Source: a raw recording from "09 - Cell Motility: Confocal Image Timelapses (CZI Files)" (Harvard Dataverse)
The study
Live cells with a constitutive red reporter were imaged hourly in hydrogels (3D culture inferred). Species, cell type and gel composition are unstated. Conditions are Control, Stiff (inferred: stiffened gel) and CondMed (inferred: conditioned medium), each with three gels and three fields per gel, in four sessions.

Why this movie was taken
It is one of many recordings collected for cell tracking; this is Stiff, gel 1, field 2, last session. Left (grey): red reporter, maximum projection of 27 confocal planes (nominal step 5.67 µm), so depth is lost. Right: the same signal in red over one middle brightfield plane, used by the authors to track gel drift. Ten frames, 1 h apart, labelled hours 65-74 (possibly up to 1 h earlier); hour 0 and treatment timing and dose are unknown. Field 639 µm, 1.07 µm/pixel. Contrast is fixed within the movie and the brightest parts saturate. Drift is uncorrected: shared motion is gel or stage drift, and focus changes can alter brightness. Objects without red may lie outside the imaged depth; large brightfield outlines are unidentified.

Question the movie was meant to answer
Do the labelled cells move or change shape over these hours, beyond any drift of the whole field?

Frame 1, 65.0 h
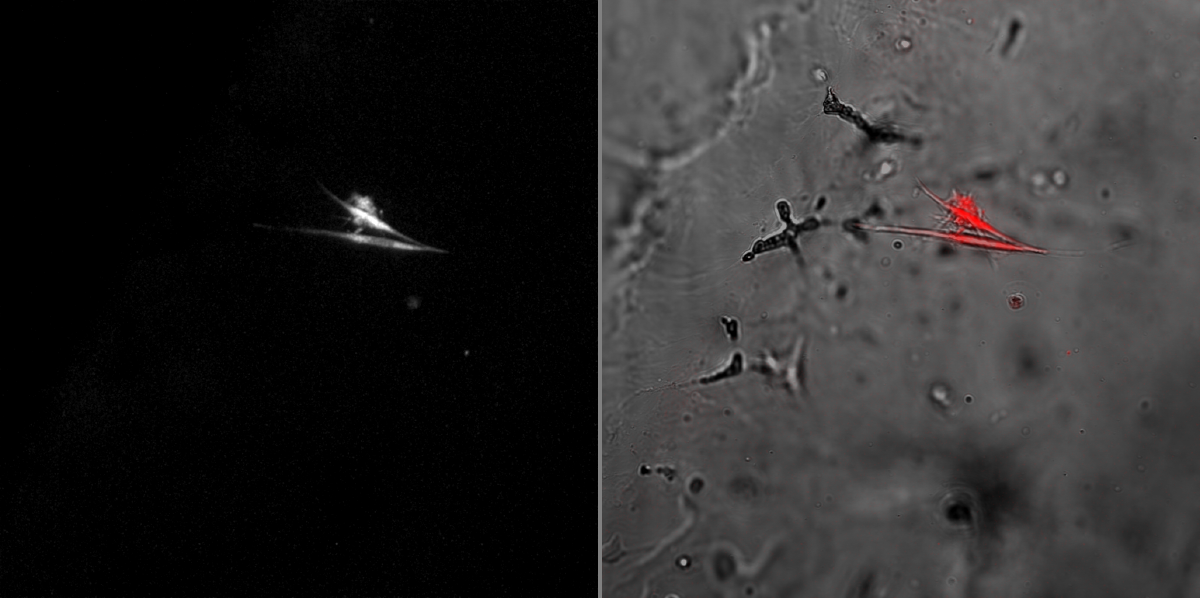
The system is a sparse population of living cells, probably embedded in a stiffened hydrogel, that make a fluorescent reporter constitutively. The reporter therefore shows where the cell body is, not which pathway is active. In other 3D cultures, elongated cells move by extending actin-based protrusions, gripping the matrix through integrins and pulling the rear forward with myosin. A stiffer, tighter gel can strengthen that grip but also confine the cell unless it degrades or deforms the network. The hourly frames test whether these cells migrate or remodel beyond drift of the gel.

At 65 h, at least two labelled cells appear spread and polarised. One is a slender spindle about 200 µm long; the other is shorter, lies at an angle, and seems to converge with it at one end. Their tips may touch, but the projection could also overlay cells at different depths. The shorter cell carries a bright tuft of short projections beside its body, perhaps active protrusions or blebs, or a third, rounded cell. Such long tapers suggest the cells have anchored and extended in the gel, though one frame cannot show movement. A faint round body nearby could be a rounded cell or a remnant. The dark branched bodies lack detectable reporter, so their identity and viability are unknown.

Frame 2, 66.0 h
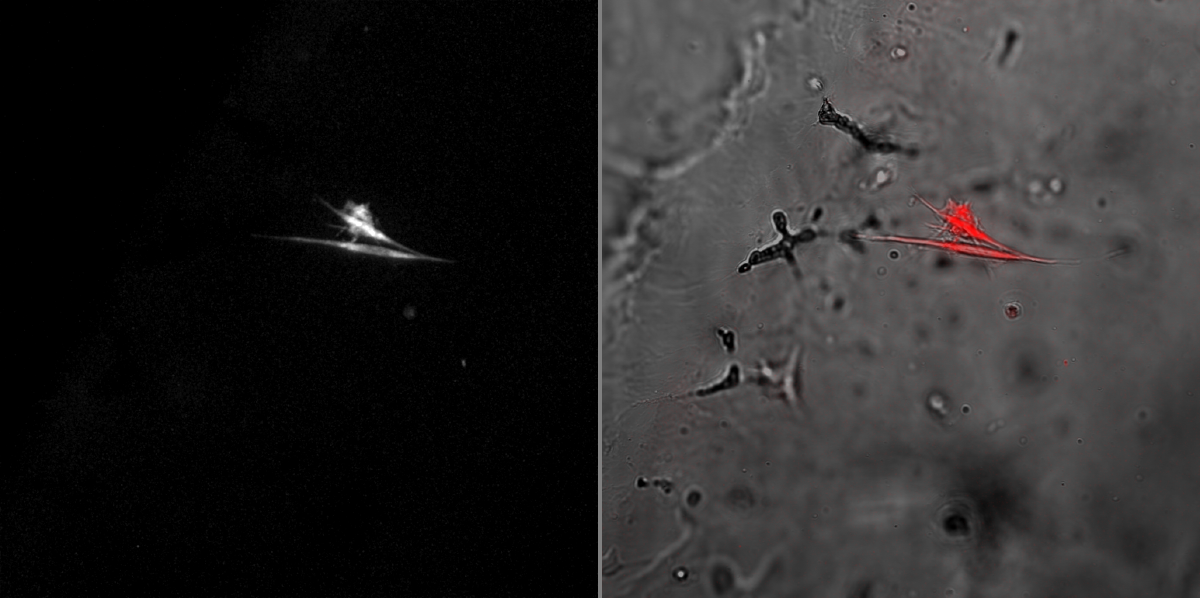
The cells redistribute their processes while their bodies stay anchored. The dark branched bodies and the faint round body all shift together by about 11 µm, so most of the cells' apparent displacement is gel or stage drift. After allowing for that, the reporter-filled tip at the converging end lies roughly 10 µm farther out, whereas the spindle's opposite tip has barely moved. The two cells overlap there, so either could own the advancing tip. That would suit a cell extending a protrusion along its axis without yet pulling its body forward. The shorter cell's far process does the reverse and loses several micrometres of its visible end. The spindle's opposite taper, very faint an hour ago, becomes clearly brighter relative to the cell body. Cytoplasm may be flowing into it, though that end looks slightly out of focus in brightfield, so tilt could contribute.

The shorter cell's body keeps its place relative to the gel, but its tuft changes outline, becoming broader and more angular. The fine projections still reach sideways and toward the spindle. Such remodelling without net movement favours active protrusions, probably actin-driven, over inert debris, although a third cell remains possible. The converging ends still overlap in projection, so contact remains unproven.

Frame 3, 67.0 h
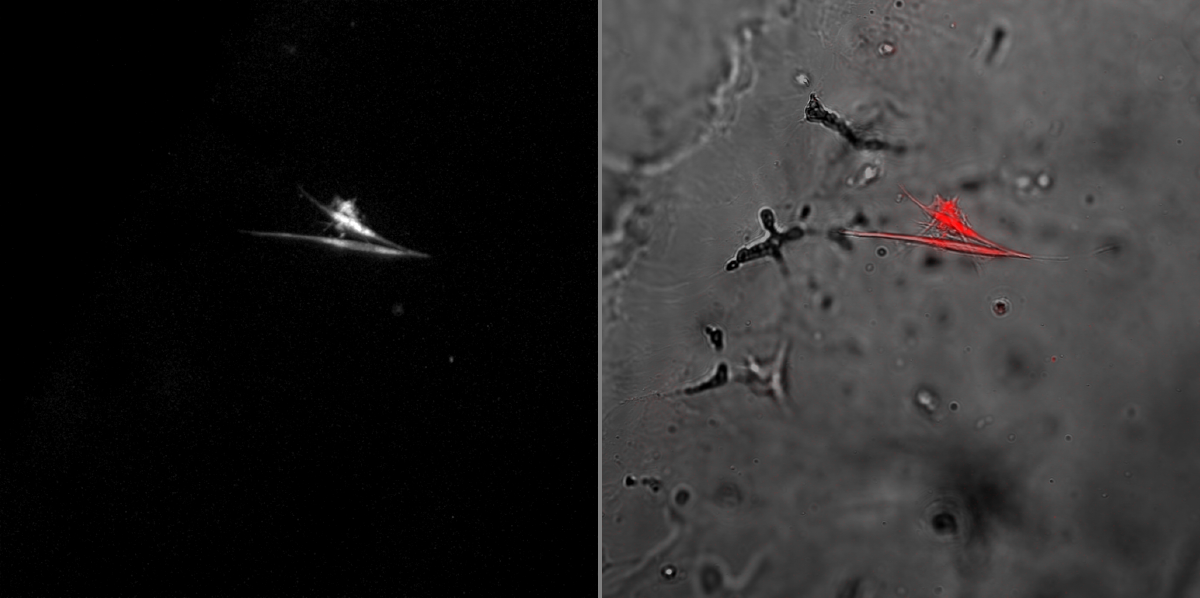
The cells keep reshaping their processes while their bodies stay in place, and the extension seen last hour did not last. The whole gel shifts again by about 13 µm, carrying the dark bodies and the faint round body with it. Beyond that shift, the reporter-filled tip at the converging end lies about 12 µm farther back, while the spindle's opposite end is unmoved and its taper brightens further relative to the body. This fits a probing protrusion that failed to hold its grip and withdrew, perhaps through actomyosin contraction. A fine brightfield line still continues beyond the tip, so a thin process may persist with too little reporter to detect.

The shorter cell's far process reaches roughly 8-10 µm outward and brightens. Its tuft changes outline again without leaving the body, consistent with local protrusion turnover rather than migration. The round body loses about a third of its signal while the cells hardly dim, so it may be losing reporter, although a focus change could contribute.

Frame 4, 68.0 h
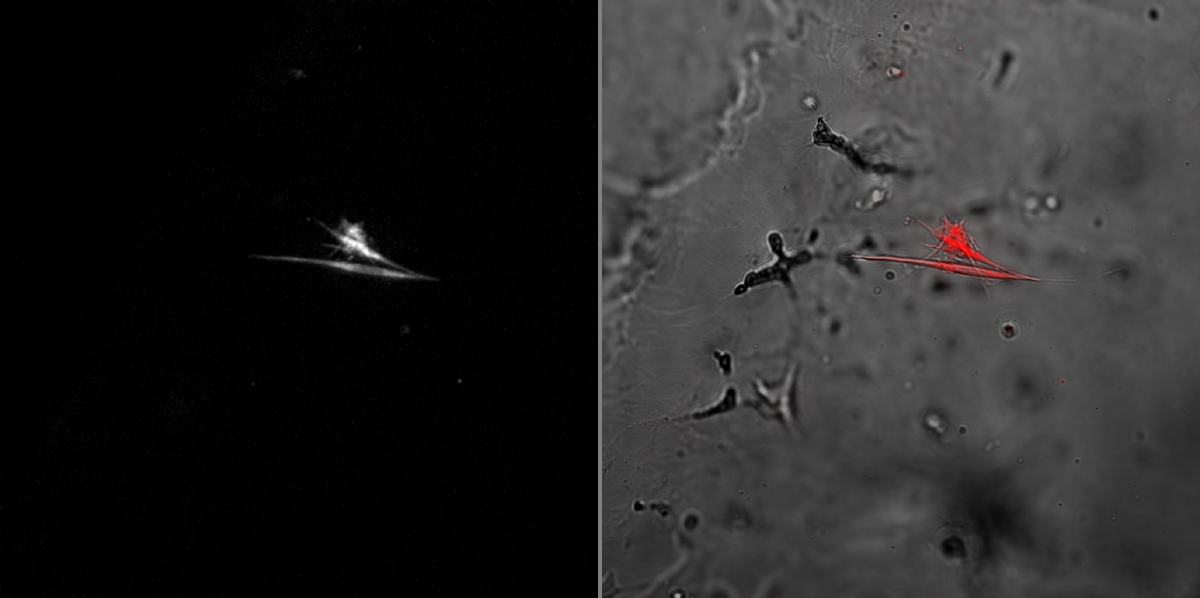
The cells mainly turn over their fine processes while their bodies stay anchored. The gel shifts by about 26 µm, its largest hourly shift so far, and the labelled cells, dark bodies and faint round body all go with it. Once that is removed, both ends of the spindle stay within a few micrometres of their previous positions, so last hour's pull-back at the converging end neither continues nor reverses. The fine brightfield line beyond that end persists, which allows for a thin remaining process, though a matrix fibre or track would look similar.

The shorter cell's far process withdraws by roughly 15 µm and dims, more than undoing last hour's reach. Its tuft keeps its place, but individual spikes change, with a thin one toward the spindle's opposite end becoming clearer. This probably reflects actin-based probing without lasting adhesion or traction, although a process tilting out of the imaged depth could also look shorter. Neither cell shows net migration.

The round body's signal halves again, far more than the labelled cells dim, while its brightfield outline remains. That favours loss of reporter, as from a leaking or dying cell, over a general fall in detection.

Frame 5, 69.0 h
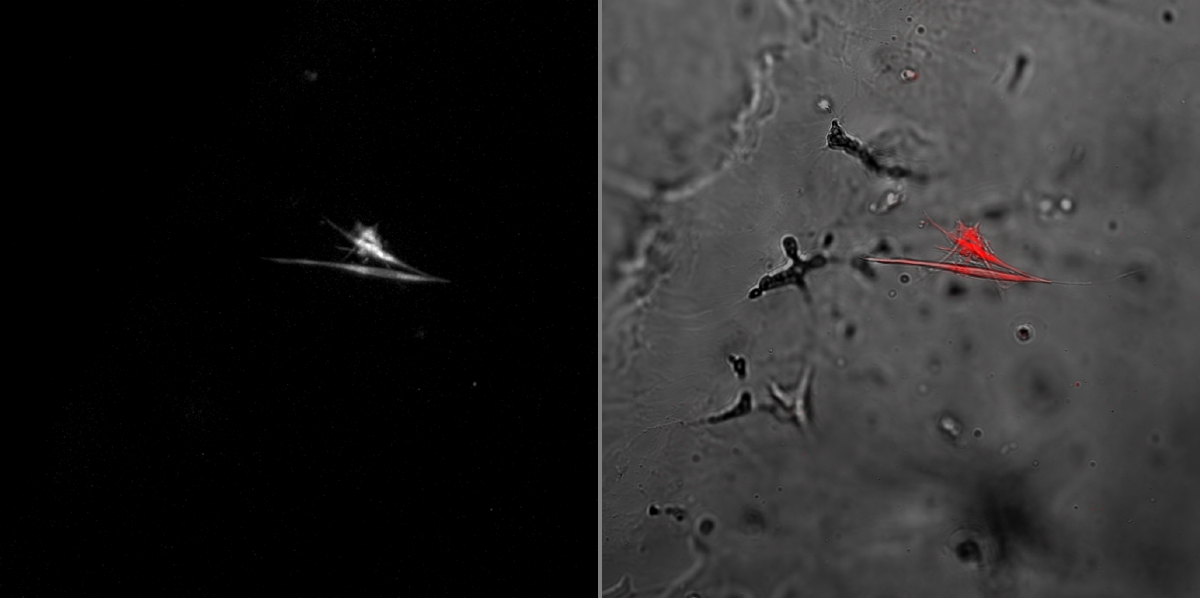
The shorter cell pushes its far process out again by about 8 µm, recovering roughly half of last hour's loss, while both cell bodies stay anchored. The dark bodies and the faint round body shift together by about 16 µm and carry the labelled cells with them. Relative to the gel, the spindle's converging tip lies perhaps 4 µm farther back and its other end is nearly still, too little to count clearly as retraction or migration. The fine brightfield line beyond the tip persists.

The shorter cell keeps its tuft, and its two most prominent outward spikes are recognisable from the previous hour. In other cells, a bleb swells for about 10-30 s and retracts within 1-2 min (PMC4632591), so this persistence favours adhered protrusions, though hourly sampling cannot exclude re-formation. A fine spike appears to cross the spindle and emerge faintly on its other side. The cell probably balances actomyosin tension against matrix adhesion, so that a process can extend without net traction on the body. Confinement by the gel would look the same, and these frames cannot separate the two.

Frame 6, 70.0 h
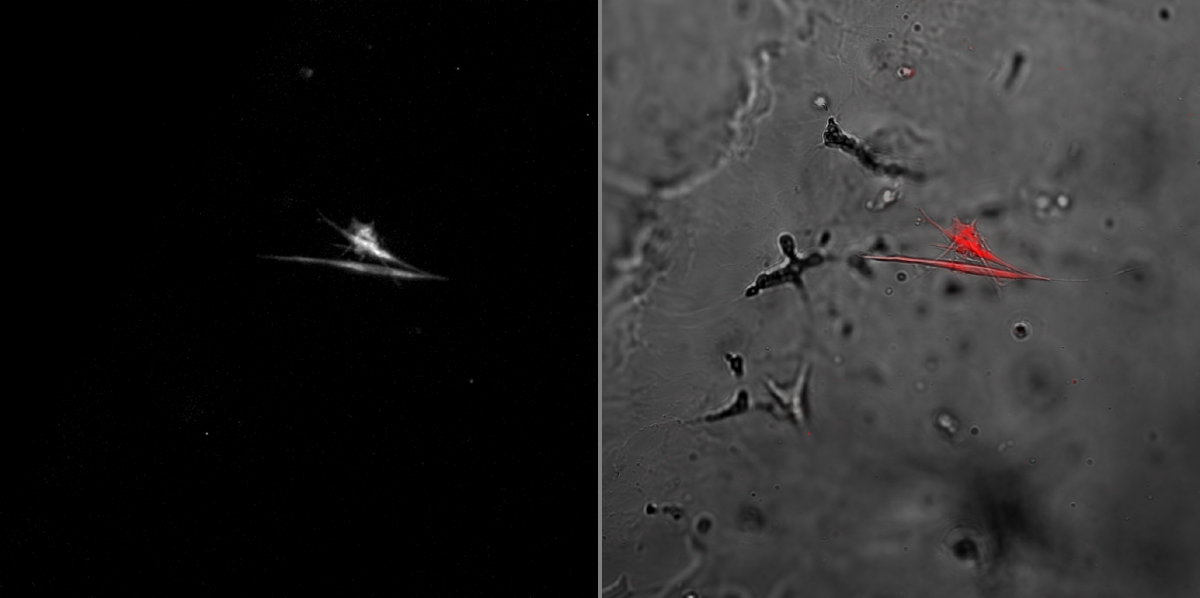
The labelled cells hold their positions through the quietest hour so far, with remodelling limited to fine processes. The dark bodies and round body shift together by only about 4-5 µm, the smallest drift so far. Relative to them, both spindle tips stay within about 2-3 µm, so the small shortening suspected last hour does not continue. The fine line beyond the converging end also persists.

The faint end of the shorter cell's far process may reach about 5 µm farther outward, close to the measurement limit. Its upper spikes seem a few micrometres longer, while the side spike toward the spindle's far end barely moves. The fine spike that crosses the spindle shows more clearly beyond it. This suggests some protrusions are anchored while others still grow, probably through actin assembly, though a small focus change could mimic it. Both cells and several spikes have sharp brightfield edges, so they probably lie at similar depths. That makes contact more plausible, but does not prove it.

The round body has now lost most of its reporter signal but keeps its outline, which strengthens the case for a leaking or dying cell.

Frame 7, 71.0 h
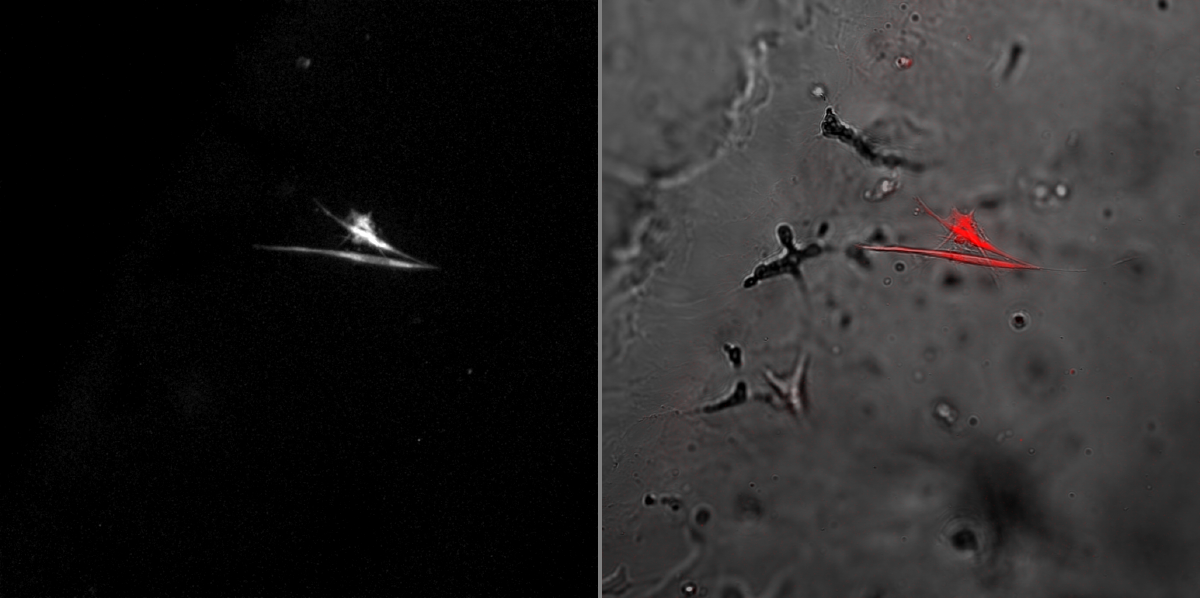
The spindle-shaped cell and its neighbour stay anchored, but the reporter-filled tip where they converge withdraws modestly. The dark bodies and faint round body shift together by about 10 µm. Beyond that drift, the converging tip lies roughly 6 µm farther back, while the spindle's opposite end stays within a few micrometres. The shorter cell's far process brightens and may reach a few micrometres farther, although the whole image is brighter, which would make its faint end easier to see. Either cell could own the receding tip. Local loss of adhesion with actomyosin shortening would produce this, and the fine brightfield line still running beyond it fits a thin process emptied of cytoplasm, or a matrix fibre.

The shorter cell keeps its main outward spikes, but the more lateral of its two side spikes fades by about half even as the cell brightens, which suggests selective protrusion loss. Cell and background signal rise together, and other fields from this session, including a control gel, brighten at the same hour, so stronger expression or contraction cannot be inferred. Faint signal around some dark bodies is likewise too diffuse to show that they make reporter.

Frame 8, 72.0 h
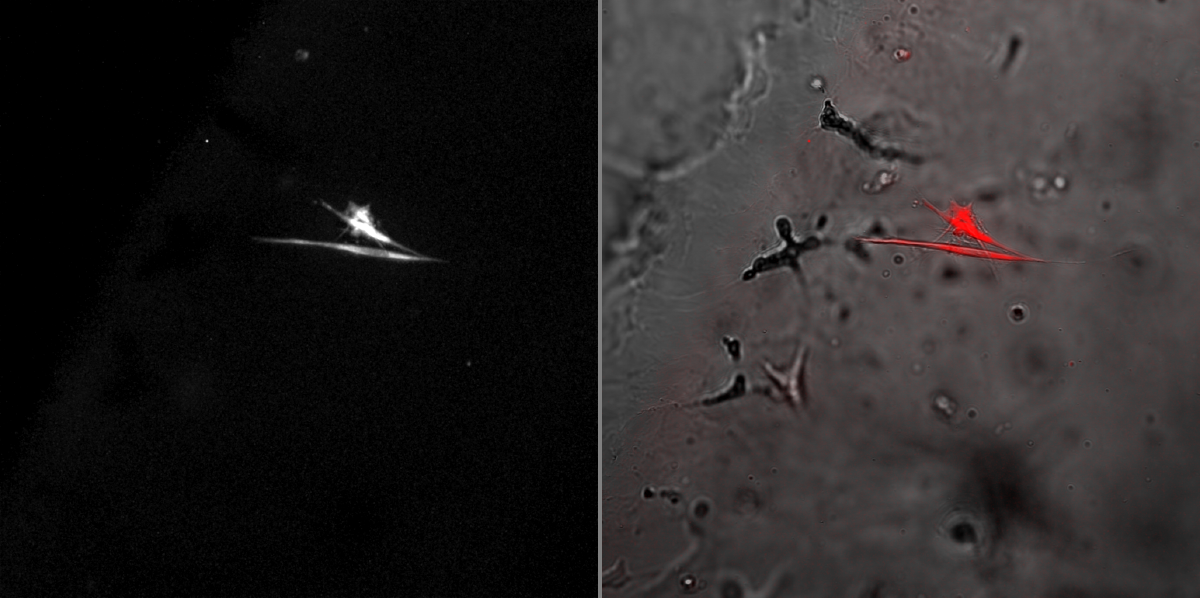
The two labelled cells stay anchored while their processes turn over. The dark bodies and round body drift together by about 8 µm. Beyond that, the reporter-filled tip where the cells converge reaches roughly 5-10 µm farther out along the fine brightfield line, undoing last hour's withdrawal, while the spindle's opposite end barely moves. Actin-driven regrowth along an existing process or track, which refills with cytoplasm, would explain this back-and-forth; either cell could own the tip.

The shorter cell's far process does the opposite: its continuous part ends perhaps 6-12 µm farther in. The faint dot now standing beyond its end is not a fragment left by this retraction, because a pair of small round bodies has sat there in brightfield since the first hour; they may be vesicles, debris or particles held in the matrix. Background haze and the cell's signal have both risen, which could help reveal faint tips but would not shorten this one; a tilt could affect both ends. The tuft keeps its main outward spikes. Its diagonal side spike is still distinct, but the more lateral one stays reduced although the cell is brighter, which supports a real loss last hour.

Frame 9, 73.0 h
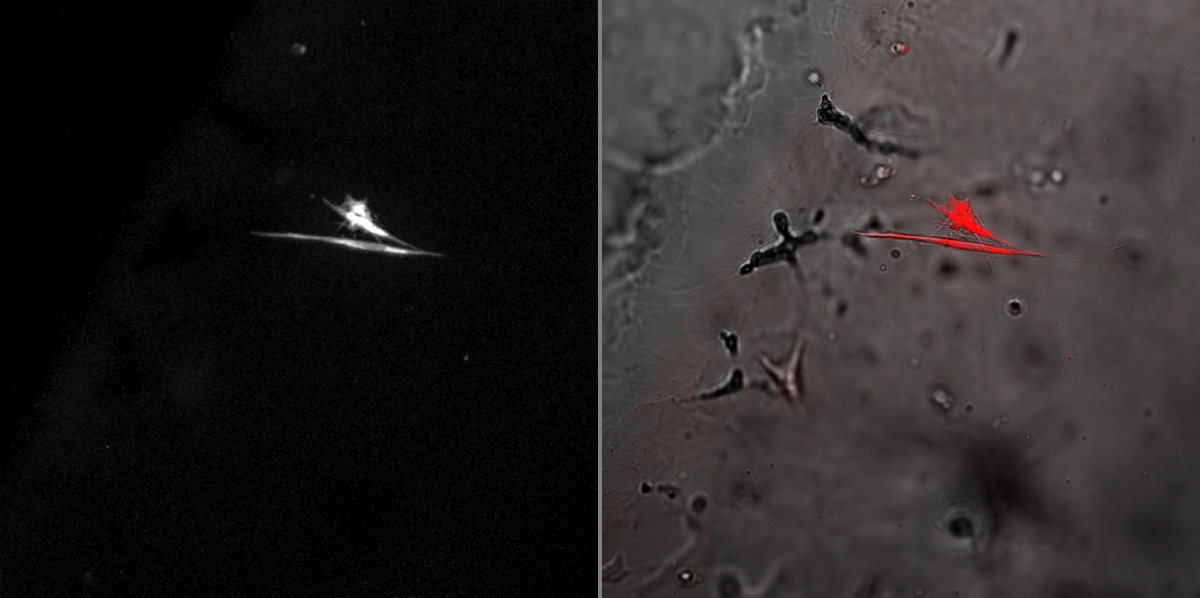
The shorter cell continues to withdraw its far process while both cell bodies stay anchored. The dark bodies and faint round body drift together by only about 7 µm. Beyond that, the continuous part of this process ends roughly 7-12 µm farther in, extending last hour's change, and its dense part is shorter in brightfield too, with only a faint line beyond. This favours actomyosin pulling cytoplasm back along a thinned strand or an empty track, rather than reporter dimming alone. The faint dot beyond it moves with the gel, so the gap widens as the process shrinks. The dot is one of the long-standing small bodies beside this process and serves as a local landmark: the cell body keeps its distance from it to within about a micrometre. A tilt out of the imaged depth could still contribute, but the spindle's ends show no matching change.

The tip where the cells converge stays within a few micrometres of its place relative to the gel, so last hour's regrowth neither clearly continues nor reverses. The shorter cell's tuft keeps its main spikes with slightly altered outlines, consistent with continued local remodelling without migration.

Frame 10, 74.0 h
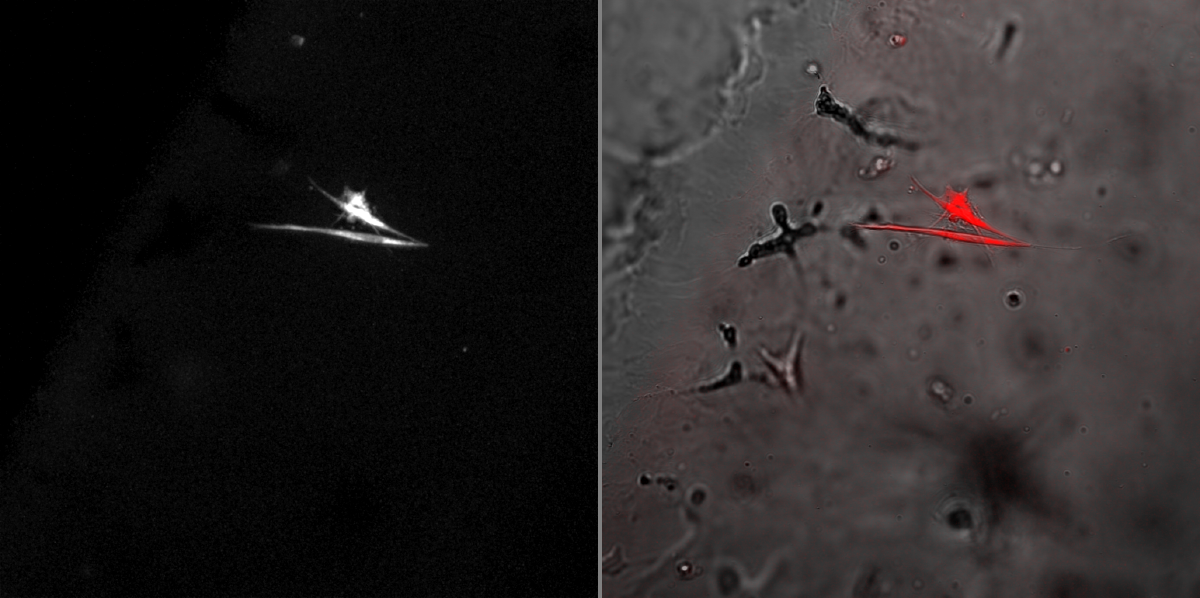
The shorter cell reverses its retreat and pushes its far process out again, while both cell bodies stay anchored. The gel drifts by about 9 µm. Beyond that, this process reaches roughly 18 µm farther out, passing beside the small matrix-bound body that shows as a faint dot and returning close to its longest earlier extent. Regrowth to a former end point suggests the cell reuses an existing strand or track.

The tip at the converging end withdraws about 16 µm, and the fine brightfield line still runs beyond it. These ends also moved oppositely at 66, 67 and 72 h, so the tip may belong to the shorter cell, with its two protrusions competing for actin, membrane or tension; in neutrophils, protrusion raises membrane tension that restrains actin assembly elsewhere (PMC4900667). Tilt could mimic this. The fine spike that crosses the spindle, seen at 69-70 h, is clear again, and its brightfield line has been there throughout, so it is a persistent projection rather than a new one.

The round body now shows no reporter above background, although the cells are at their brightest and its outline remains, as expected if it has leaked its contents. Across these hours, the labelled cells remodel their processes repeatedly but show no clear net migration beyond drift.

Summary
At least two labelled cells, probably embedded in a stiffened hydrogel, hold long, polarised shapes and repeatedly remodel their processes while their bodies stay anchored. In other 3D cultures, actin pushes protrusions out, integrins grip the matrix and myosin pulls. Here the protrusions probably advance and withdraw without enough lasting traction, or enough open space, to carry the body along.

The reporter-filled tip where the cells converge advanced by about 10 µm at 66 h, withdrew about 12 µm at 67 h, shortened again by 4-6 µm at 69 and 71 h, regrew at 72 h and withdrew about 16 µm at 74 h. The spindle's opposite end barely moved, though its taper brightened relative to the body over the first hours. The shorter cell's far process shortened slightly at 66 h, lengthened at 67 h, withdrew about 15 µm at 68 h, regrew over 69-70 h, withdrew over 72-73 h and re-extended about 18 µm at 74 h. Its tuft kept its place while spikes changed, and one side spike faded for good from 71 h. Hour 70 was the quietest. A separate round body lost its reporter signal steadily and showed none by 74 h, while keeping its outline; it was probably a leaking or dying cell. Some dark bodies kept their branched shape, but their identity and viability are unknown.

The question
The labelled cells change shape, but neither body clearly migrates beyond drift. The gel shifts by about 4-26 µm per hour, and the labelled bodies shift with it. The gel is not perfectly rigid: landmarks at different places and depths drift apart by up to about 20 µm over nine hours, so the nearest ones matter most. Against a small matrix-bound body beside it, the shorter cell's body stays within 1-2 µm from 66 to 74 h, and the spindle's body stays within a few micrometres. Comparing 65 with 74 h, the spindle's anchored end stays within several micrometres, whereas the converging tip ends roughly 12-14 µm farther back. The 67, 68, 72 and 74 h frames best show the remodelling; 70 h shows stability.

The movie answers partly. It is fairly clear for lateral body movement over nine hours, but projection hides depth movement, focus or tilt could alter faint tips, and so few cells cannot show a stiffness effect.

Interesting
1. The shorter cell's far process and the converging tip tended to change in opposite directions, most clearly at 67, 72 and 74 h; across the nine hourly steps the two changes correlate at about -0.7 to -0.8. One cell's protrusions may compete for actin, membrane or tension, as membrane tension restrains distant protrusions in neutrophils (PMC4900667). Confidence is low to moderate, because tip ownership is uncertain, steps are few and tilt could mimic this. Membrane labelling and 3D imaging every few minutes, with and without myosin inhibition, would test it.

2. The shorter cell keeps a spiky tuft for nine hours beside a mostly smooth spindle. Neighbouring cells may differ in adhesion, local matrix or state, or the tuft may be a third cell. Persistence is clear; cause is uncertain. Nuclear, actin and adhesion staining of the same cells would help.

3. The round body goes dark while its neighbours brighten. Loss of membrane integrity would release a soluble reporter and leave the outline, whereas a focus change should blur the outline too. The loss is clear; death is inferred. A membrane-impermeant viability dye would test it.

4. Red-channel haze, bounded by a diagonal edge that travels with the gel, falls to 70 h and then rises by 72-74 h, and some branched bodies appear as shadows within it. Cells and haze follow the same course in a control gel and another stiff gel from this session, so a shared imaging or medium change is far likelier than reporter released by these cells.

